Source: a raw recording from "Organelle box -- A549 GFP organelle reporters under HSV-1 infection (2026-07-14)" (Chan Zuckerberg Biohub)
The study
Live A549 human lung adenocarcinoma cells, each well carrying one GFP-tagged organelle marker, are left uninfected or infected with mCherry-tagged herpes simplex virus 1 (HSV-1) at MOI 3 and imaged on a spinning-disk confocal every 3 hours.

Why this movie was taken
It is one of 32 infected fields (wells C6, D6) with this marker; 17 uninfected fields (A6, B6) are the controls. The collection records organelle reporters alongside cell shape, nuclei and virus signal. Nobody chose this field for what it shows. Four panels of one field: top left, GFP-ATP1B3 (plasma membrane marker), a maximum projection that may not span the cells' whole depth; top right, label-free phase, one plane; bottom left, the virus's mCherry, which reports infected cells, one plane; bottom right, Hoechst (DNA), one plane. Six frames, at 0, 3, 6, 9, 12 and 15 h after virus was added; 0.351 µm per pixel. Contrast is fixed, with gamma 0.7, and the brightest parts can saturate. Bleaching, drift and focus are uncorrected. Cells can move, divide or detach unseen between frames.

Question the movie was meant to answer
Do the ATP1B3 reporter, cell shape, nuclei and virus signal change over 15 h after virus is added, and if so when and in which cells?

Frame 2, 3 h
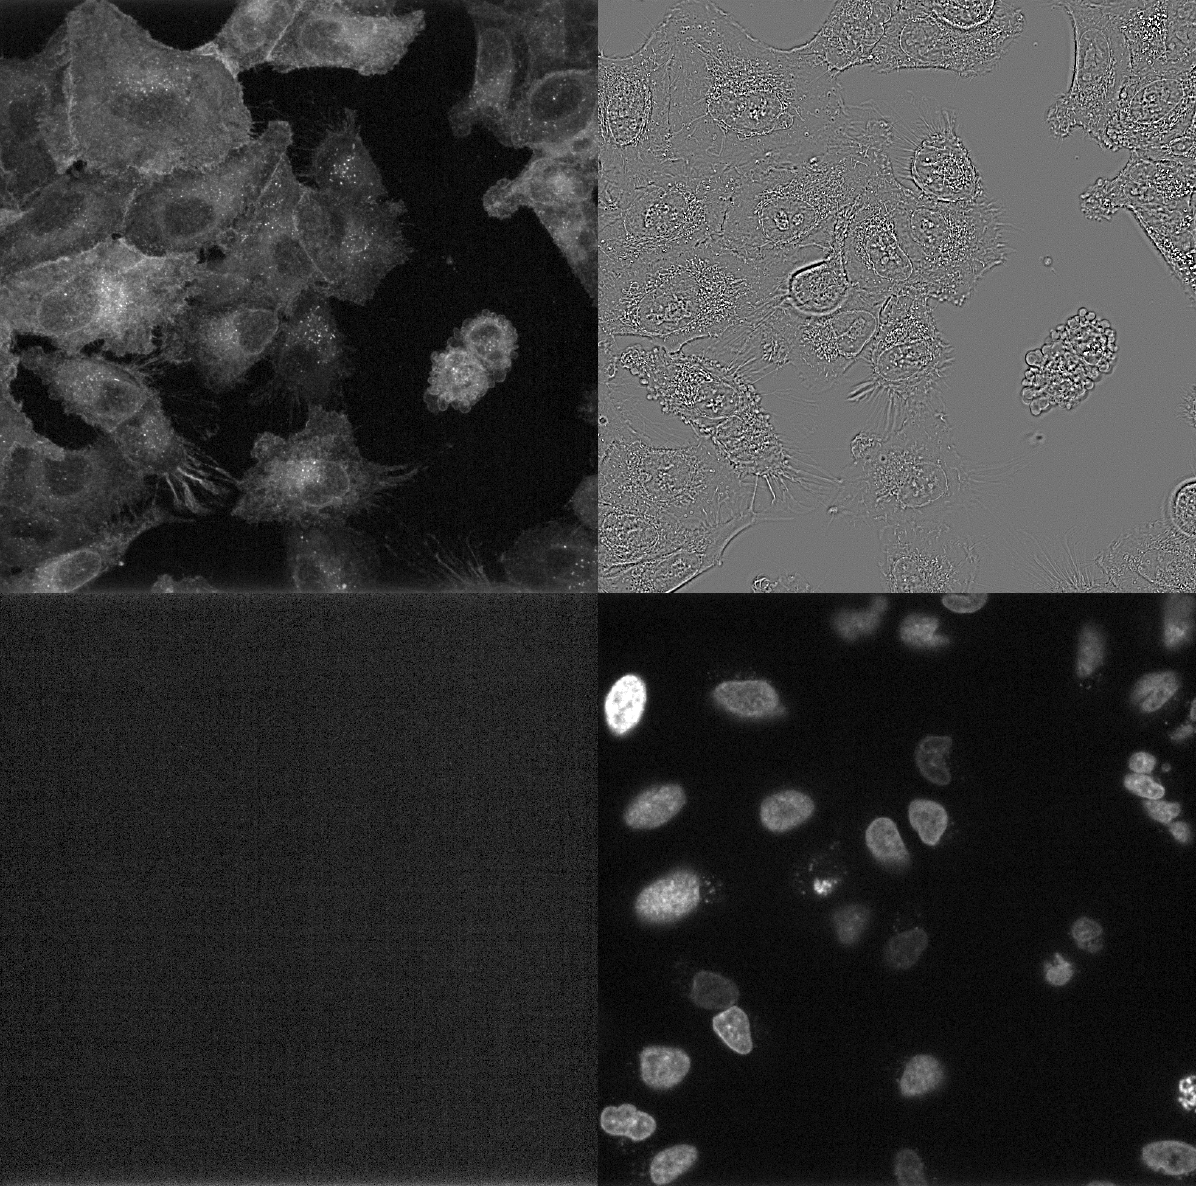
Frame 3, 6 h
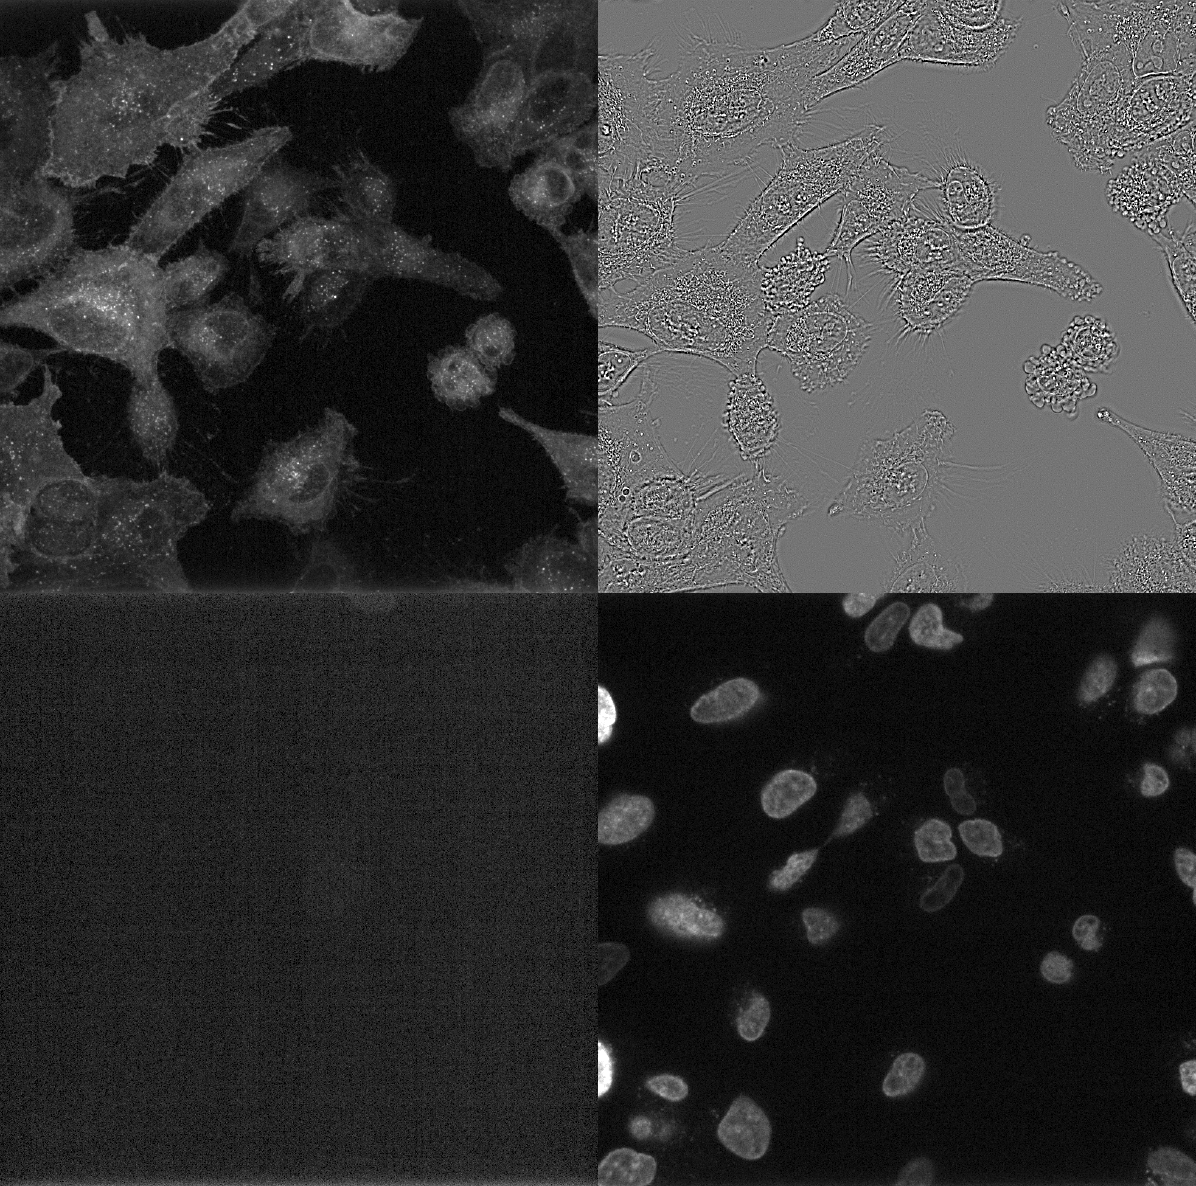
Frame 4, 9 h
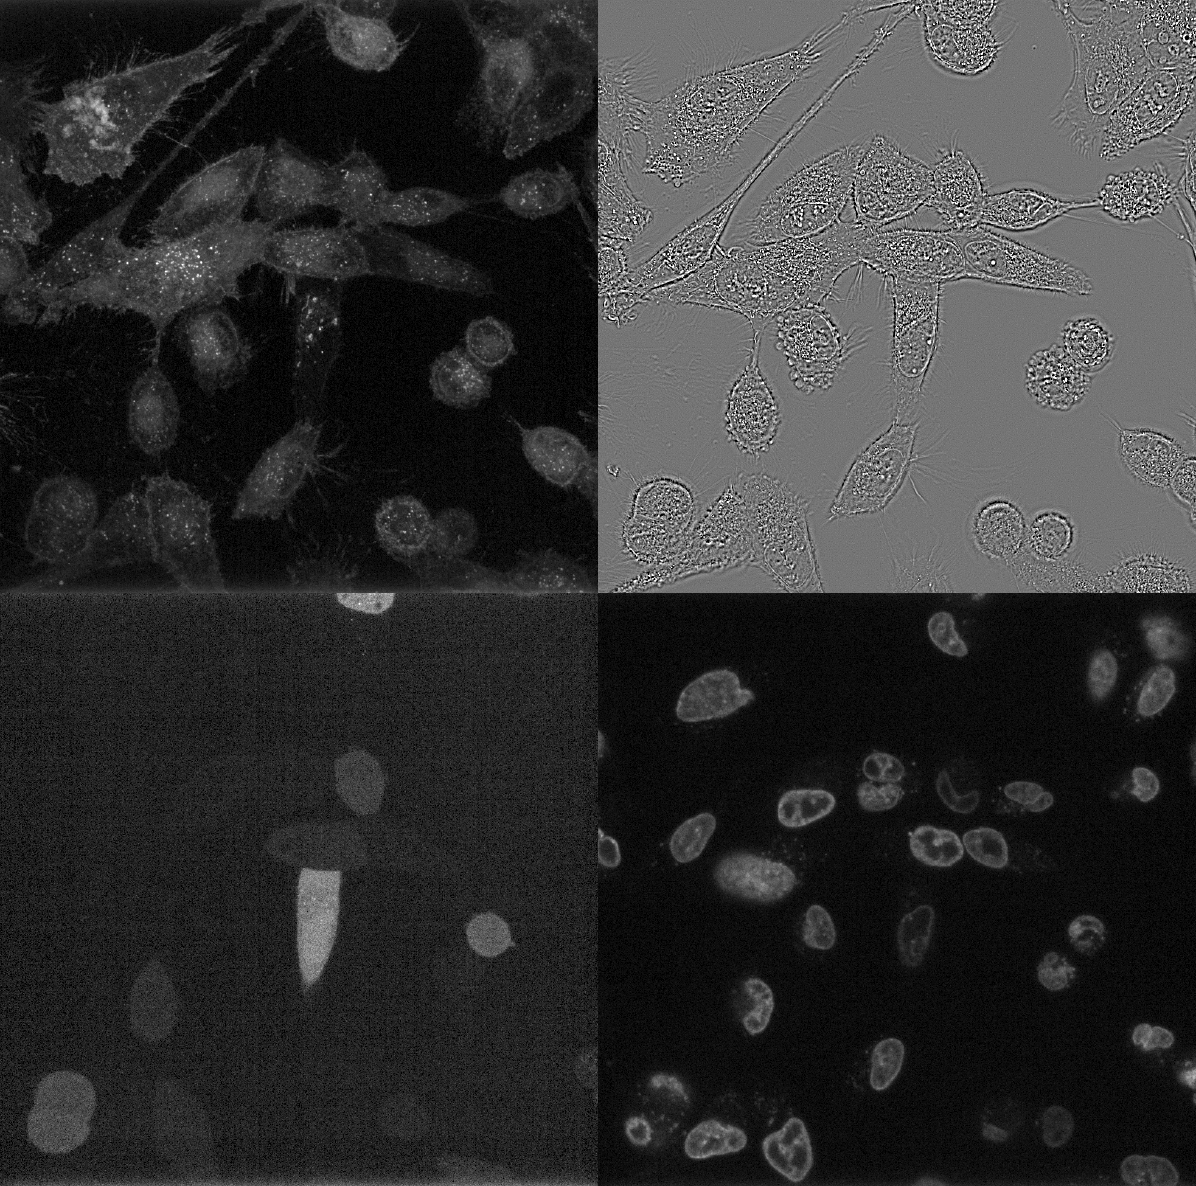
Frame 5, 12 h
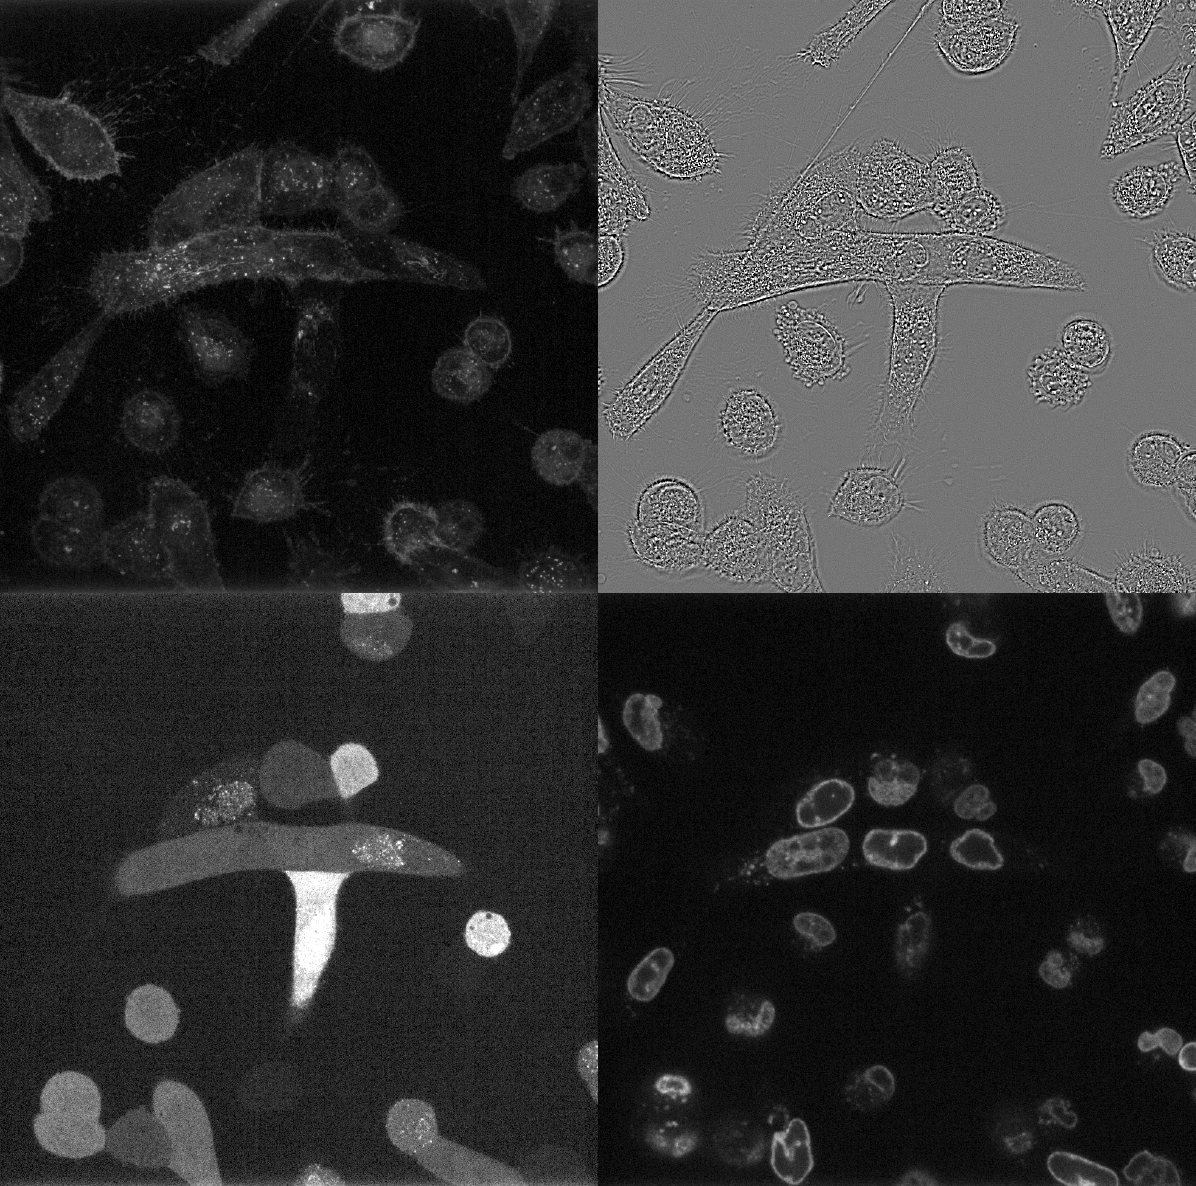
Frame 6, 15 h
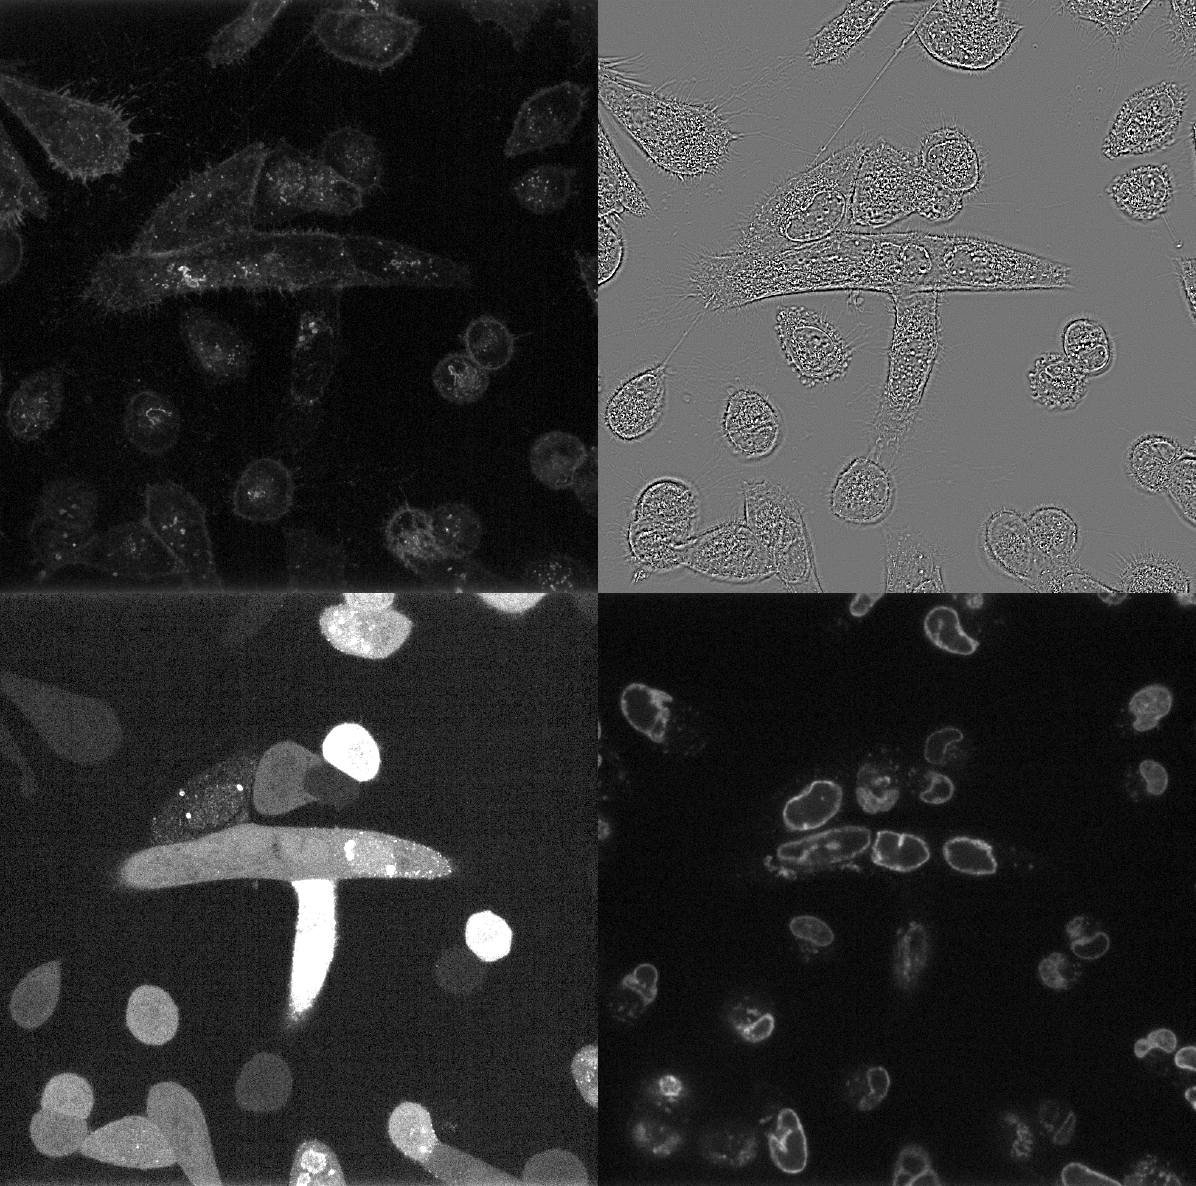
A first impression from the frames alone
A late nucleus may be converted to the infected state after its cell joins a syncytium. Frames: at 9 h this nucleus is large and textured and its cell is mCherry-negative. At 12 h the even mCherry of the band surrounds it but the chromatin is still textured. By 15 h it is hollow and rimmed like the other two. Inference: fusion may have brought viral proteins, capsids or genomes to a nucleus that lagged, so infection passes through shared cytoplasm faster than through released virus. Its own slow infection from the inoculum gives the same order of events, and one example cannot separate them.

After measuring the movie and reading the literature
Late nuclei hollow out after joining infected syncytia
In two of two traceable cases, a nucleus whose cell showed no virus signal came to lie in the evenly red shared cytoplasm of a fused herpes-infected cell while its DNA still looked largely normal, and its DNA moved to the rim over the next 3 to 6 hours; unfused late cells change about as fast, so fusion is not shown to be the cause.

The tests that would show cause could not be run: no marker tells whether these nuclei already held viral genomes, fusion was not blocked, and frames are 3 h apart. The one available comparison, with unfused late cells, came out against a special or faster effect of fusion.

HSV-1 replicates in the nucleus and pushes host DNA to its rim. In the main movie the large left nucleus belongs to a cell with no mCherry above its 6 h level at 9 h, beside a positive cell. By 12 h the mCherry step is gone and the level is even across both. The void fraction of this nucleus is 0.00, 0.17 and 0.39 at 9, 12 and 15 h; its neighbours start at 0.54-0.62. Two points weaken the first reading: voids are already there at 12 h, and at 15 h the nucleus is rimmed but not as empty as the others. It is also out of focus at 9 h.

A clearer second case is in another well. In field_D_6_12 two cells are separate at 6 h, the left without mCherry and smooth, the right already hollow (0.61). At 9 h they share even mCherry while the left nucleus is still textured; it then goes from void 0.05 to 0.51 and 0.74. Thus 2 of 2 late nuclei that could be traced through fusion converted within 3-6 h of the first shared frame. A third, in field_D_6_1, is only partial, because small voids were present when first seen in shared cytoplasm. Nuclei in one cytoplasm therefore do not convert at once.

Against cause: an unfused cell in field_D_6_1 goes 0.00, 0.05, 0.62 over 9-15 h, and by eye 4 of 20 late-positive tracks convert without evident fusion. High mCherry with little void, seen in 2 of 2 fused nuclei, is not special: about 13 other of 44 nuclei match it, though many are rounded or blurred. Automatic tracks show no difference between cells that become positive and those that do not (0.15 each).

Image handling: Hoechst and mCherry are single planes, so a plane shift can hide or reveal voids; it may shift the timing in the main movie but cannot easily explain the sharper second case. GFP is a projection and was not used to prove fusion. The two cases are the traceable ones in four infected fields, not a random sample.

No paper accompanies the record. The nearest paper opened is PMC4431828, on VZV fusion bringing nuclei and viral proteins into shared cytoplasm. What is left is a time order in two nuclei for HSV-1. Untagged genomes leave inoculum infection the leading explanation.

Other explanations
1. Own slow infection from the inoculum. For: MOI 3, unfused late cells convert on a similar schedule, onset spread over 3 h is published. Against: both nuclei lacked visible voids or mCherry before sharing; weak, as mCherry appears late. About 45%.
2. Genomes, capsids or proteins delivered by fusion. For: order in 2 of 2, nucleus still textured in the first shared frame in field_D_6_12. Against: voids already in the first shared frame in the main movie, no visible speed advantage. About 30%.
3. Spread by virus across the junction before fusion. For: contact with positive cells. Cannot be separated. About 15%.
4. Focus and plane changes. The main nucleus is out of plane at 9 h; the field_D_6_12 nucleus is reasonably sharp from 6 h (edge/rim 0.72-1.04), so this cannot explain both. About 10% for timing.
5. Overlap or equal expression instead of fusion. Against: level mCherry after a clear step in both. Separate question from 1-4; about 10%.
6. Bleaching of Hoechst. Against: rims persist and uninfected nuclei do not hollow. Under 5%.

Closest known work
Nearest: PMC4431828 (opened, passages): VZV-infected cells fuse with neurons, neuronal nuclei lie in polykaryons, viral proteins move in bulk; similar transfer to axons for HSV-1. Same: a newly recruited nucleus in shared infected cytoplasm. Differs: no timing of the recipient nucleus's chromatin in the passages read.
PMC5962101 (opened, passages): wild-type HSV-1 rarely fuses cells; a gB syncytial mutant prefers uninfected neighbours. Fusion scored, not nuclear timing.
PMC6832731 (opened, passages): time-lapse of HSV-1 replication compartments and chromatin marginalisation. Same nuclear change, no fusion.
PMC5671993 (opened, passages): mCherry onset at MOI 5 differs by more than 3 h between cells. Explains late cells, no syncytia.
Search listings only: PMC5378911, PMC8673650; PMC5094736, HIV cell-to-cell spread and earlier expression.
Left as new: following a single recipient nucleus before and after HSV-1 fusion, in 2 cases.

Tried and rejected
Automatic rim/core includes Hoechst puncta outside the nucleus at 15 h, so fitted ellipses were used; a first fit printed nothing.
Automatic track test: median rim/core change over 6 h was 0.15 in infected tracks that became mCherry-positive (n = 7) and 0.15 in those staying negative (n = 20), 0.07 in uninfected (n = 54). It shows no link between mCherry and conversion, and is dominated by rounding and focus.
I had argued that mCherry ahead of chromatin marks fusion; the count in a check showed it is not specific, so it is now only compatible evidence.
The larger multinucleate cell at the top of field_D_6_12 has mixed nuclei at 12 and 15 h but single nuclei could not be traced through fusion.
Not possible here: a genome or ICP4/ICP8 marker, fusion block, minute-scale timing.

